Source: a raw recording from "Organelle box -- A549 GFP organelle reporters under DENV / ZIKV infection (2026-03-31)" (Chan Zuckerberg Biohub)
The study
Live A549 human lung adenocarcinoma cells, each well carrying one GFP-tagged organelle marker, were imaged in 3D every 6 h on a spinning-disk confocal, in two uninfected wells, one Dengue-virus well and one Zika-virus well per marker. The collection allows organelle distribution and cell state to be compared with and without infection.

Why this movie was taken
It is one uninfected control field (well B5), one of 18 control fields with this marker; nobody chose it for what it shows, and it may be uneventful. Two grey panels show the same field. Left: GFP-tagged CLTA, a marker for clathrin-coated vesicles, as a maximum projection that may not span the cells' whole depth, reduced in size, gamma 0.7, fixed contrast; the brightest parts can saturate. Right: label-free phase, one plane, reconstructed from brightfield. There are 4 frames, at 0, 6, 12 and 18 h after the first frame; scale 0.352 µm per pixel. Cells can move, divide or detach unseen between frames. There is no correction for bleaching, drift or focus. Machine-predicted nucleus and membrane channels are not shown.

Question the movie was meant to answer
Without virus, how do the CLTA signal and the cells' number, shape and arrangement compare across the 18 h, as a baseline for infected wells?

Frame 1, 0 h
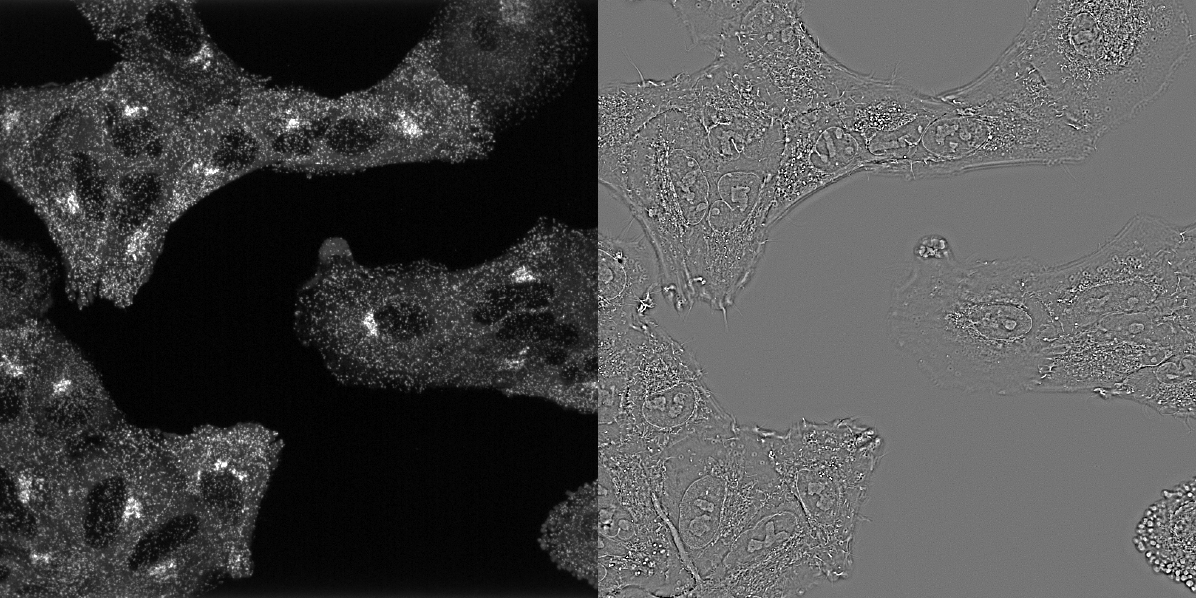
These uninfected A549 cells, epithelial-like lung carcinoma cells, are running two clathrin pathways at once, and CLTA, a clathrin light chain, marks both. Clathrin triskelia assemble from a cytosolic pool into coats that bud cargo-laden vesicles from the plasma membrane, and into coats on the trans-Golgi network and endosomes that sort cargo such as lysosomal enzymes. The fine CLTA puncta across each cell are probably mostly surface pits and vesicles; those over the dark nuclei fit membrane above or below, merged by the projection. The dense cluster beside most nuclei fits the trans-Golgi and nearby endosomes, though CLTA alone cannot separate them.

In other work, dengue and Zika viruses commonly enter by clathrin-mediated endocytosis, so this field asks how much clathrin and cell arrangement vary without virus.

At the start the cells form cohesive islands with open substrate between them. Most are flat and spread, with intact nuclei and visible nucleoli, and some island margins extend thin, puncta-bearing lamellae. One cell in the uppermost island has much weaker CLTA, probably from uneven expression. A rounded protrusion on one edge cell holds diffuse CLTA with few puncta, suggesting unassembled clathrin in a bleb or an attached cell fragment. A granular, rounded cell at the field's border may be stressed.

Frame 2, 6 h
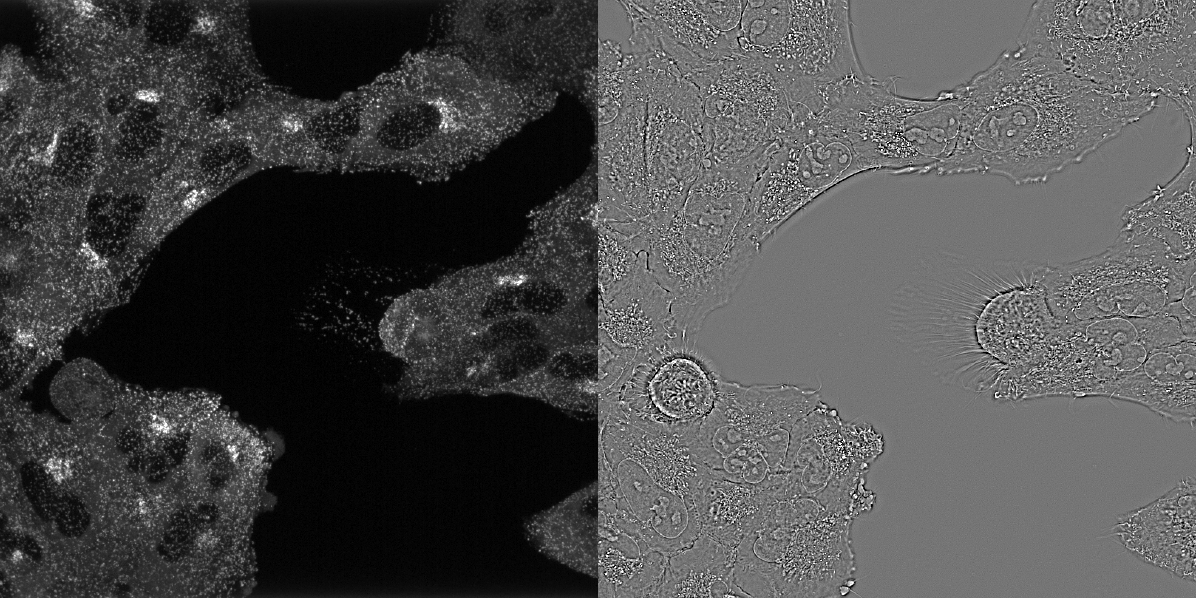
Two cells have rounded up while the islands around them spread and merge. The edge cell of the right-hand island has pulled back, leaving a fan of retraction fibres that still reaches its 0 h margin. In other work fibre tips stay in place during mitotic rounding but slip when interphase cells are detached [PMC10165398], so mitotic entry is likelier than detachment. CLTA puncta stud the fibres, so some clathrin-bearing structures stayed with the anchored membrane; in other cells, long-lived clathrin lattices associated with integrin adhesions can persist this way. This cell and the sphere on the lower-left island both lack a compact perinuclear cluster, as Golgi dispersal would predict, and the sphere's CLTA is mostly diffuse. The edge cell instead shows two hazy CLTA foci side by side, perhaps spindle-bound clathrin [PMC2518958], though neither spindle nor chromosomes are marked.

The upper island has met its left-hand neighbours, closing the inlet between them except for a small pocket behind the sphere. It has also joined the right-hand island near the field's border, turning the space between them into a closed-ended channel. Small blebs with diffuse CLTA line the lower-left island's free edge. The border cell I suspected of stress now looks spread, if it is the same cell, which weakens that reading.

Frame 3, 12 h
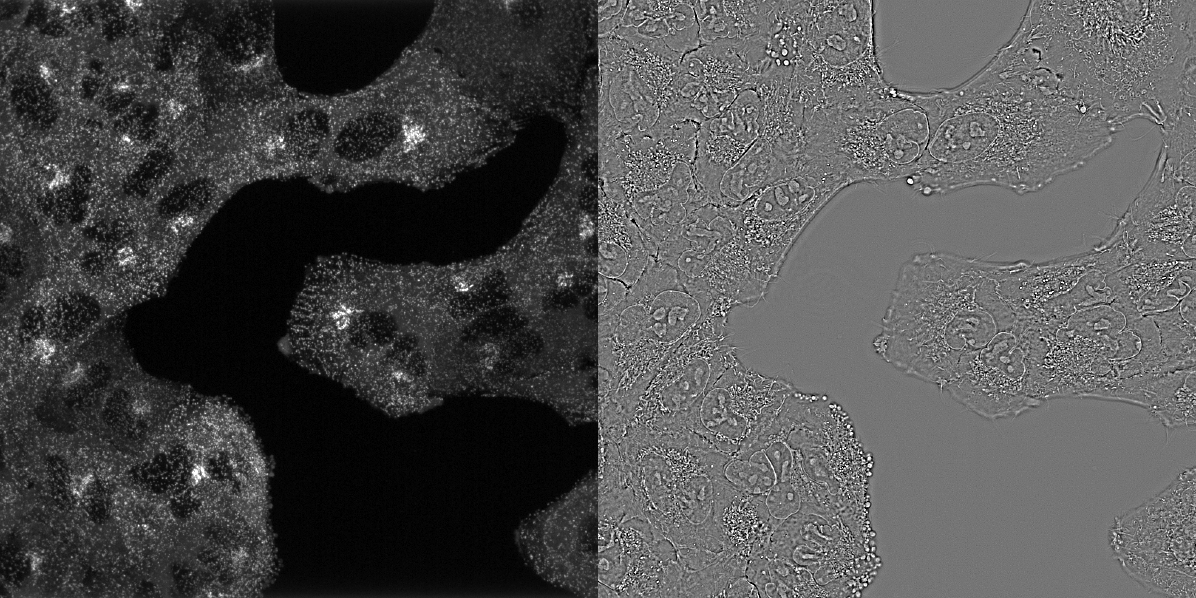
Both rounded cells have gone from the gap's edges and flat cells occupy their places, so division now explains the rounding better than detachment. At the tip of the right-hand island, two neighbouring nuclei, each near its own CLTA cluster, lie where one rounded cell stood, and their lamella again covers the ground once held by the retraction fibres. These are probably daughters that rebuilt their trans-Golgi/endosomal clathrin pools and respread along those anchored fibres, which guide daughters back over the mother's footprint in other cells [PMC7614879]; division itself fell between frames. Behind the new margin, CLTA puncta form short rows running inward from the edge, roughly parallel to the old fibres there, perhaps pits aligned with those tracks or with new adhesions and actin bundles.

Where the sphere sat, two flat cells with visible nuclei and small CLTA clusters are dimmer than their neighbours. The cell at this site was already among the dimmer ones at 0 h, so low expression passed to daughters explains this better than the diffuse signal of rounding.

The pocket left between the upper and lower-left islands has filled, completing their junction. Elsewhere puncta and perinuclear clusters persist, so uninfected cells keep both clathrin pools while rearranging.

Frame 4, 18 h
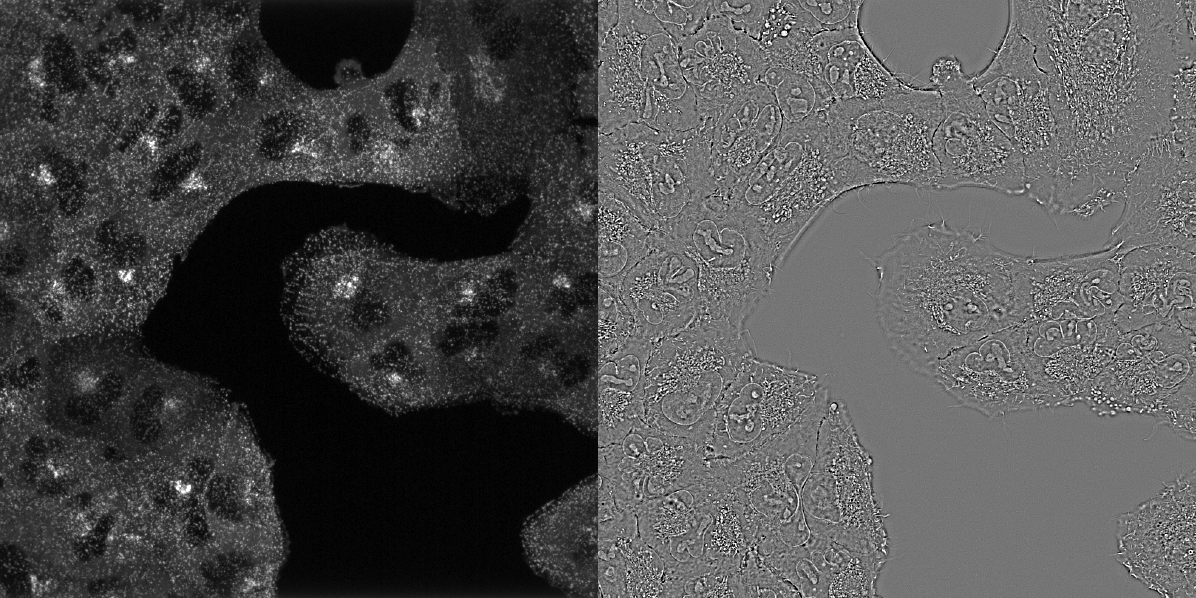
Uninfected cells keep closing the open substrate as a connected sheet: cells cover about 76% of the field, against 71% six hours ago and 59% at 0 h. The weak-CLTA part of the upper island, probably one or two cells as it contains at least two nuclei, has spread into the head of the channel between the upper and right-hand islands, filling it. The bridge beside it now holds three nuclei where two stood out at 12 h, through division or migration unseen between frames.

At the right-hand island's tip, the probable daughter has flattened into a rounded, fan-like lamella. Its short inward CLTA rows persist, still roughly parallel to the old retraction fibres at the middle of the margin. Old fibre tracks and current adhesions or actin bundles therefore both remain possible guides, since none is labelled.

The two hazy cells on the lower-left island are still dimmer than their neighbours six hours on, which fits stable low expression, though cell depth could contribute. A small rounded body with mostly diffuse CLTA at the upper opening is probably a bleb or cell fragment.

Across 18 h, puncta and juxtanuclear clusters persist through cell rounding and respreading: the baseline for infected wells.

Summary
Uninfected A549 cells maintain surface clathrin pits and vesicles, seen as scattered CLTA puncta, and juxtanuclear clusters that fit trans-Golgi and endosomal coats, while the islands grow into a more connected sheet. At 0 h most cells are flat and cohesive. At 6 h two cells have rounded and lack a compact CLTA cluster. One has retracted at the tip of the right-hand island, leaving CLTA-studded fibres that still reach its old margin. By then the upper island has also met its left-hand neighbours and joined the right-hand island near the border. By 12 h flat cells hold both rounded cells' places. At the tip, two neighbouring nuclei, each near a cluster, and a lamella over the old footprint make mitotic rounding, division and respreading the likely sequence, though no chromosomes are marked and division itself was not imaged. At 18 h weak-CLTA cells fill the head of the channel between the upper and right-hand islands, while most of the larger gap stays open.

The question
Partly answered. All four frames show puncta and juxtanuclear clusters in most spread cells. Cell cover rises from about 59% to 63, 71 and 76% of the field. Nuclei, counted roughly by eye, rise from about 20 to 35-40, but division and migration through the borders cannot be separated. Median CLTA signal in cells is nearly flat, while the contrast of puncta falls by about 20%, which focus, cell depth or bleaching could explain. Two other control fields, one in another well, show similar gains in cover and losses of puncta contrast, so these are not signs of infection. The normal range includes diffuse CLTA in a rounded cell (6 h), blebs and dim cells in every frame. Infected wells should therefore not be judged abnormal from a few such cells. Uptake rate and any infected comparison remain unmeasured.

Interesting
1. CLTA puncta remain on retraction fibres at 6 h, and short inward rows, roughly parallel to them at mid-margin, occupy the respread lamella at 12 and 18 h. Clathrin may associate with integrin adhesions that guide respreading. The puncta are clear; the link is a guess, and migratory retraction fibres in another cell type carried αVβ5 integrin but hardly any of the clathrin adaptor AP2 [PMC10920918]. Minute-scale TIRF with paxillin and integrin β5 markers, then integrin blockade, would test it.

2. The tip cell's juxtanuclear cluster lies between nucleus and free edge at 0 h, and that of a probable daughter does so at 12 and 18 h. Golgi polarity may be rebuilt after rounding. Confidence is low to moderate, from one lineage; track Golgi and nuclear markers across many edge cells, with Cdc42 inhibition.

3. The bridge's upper margin is a concave arc in all four frames, while its lower margin bulges at 12 h and is smoother at 18 h, unlike the convex tip lamella with its CLTA rows. Tension along actin cables may shape the lasting arc. The curvature is clear, the cable a guess. Image F-actin and myosin II, and cut the edge by laser to measure recoil.

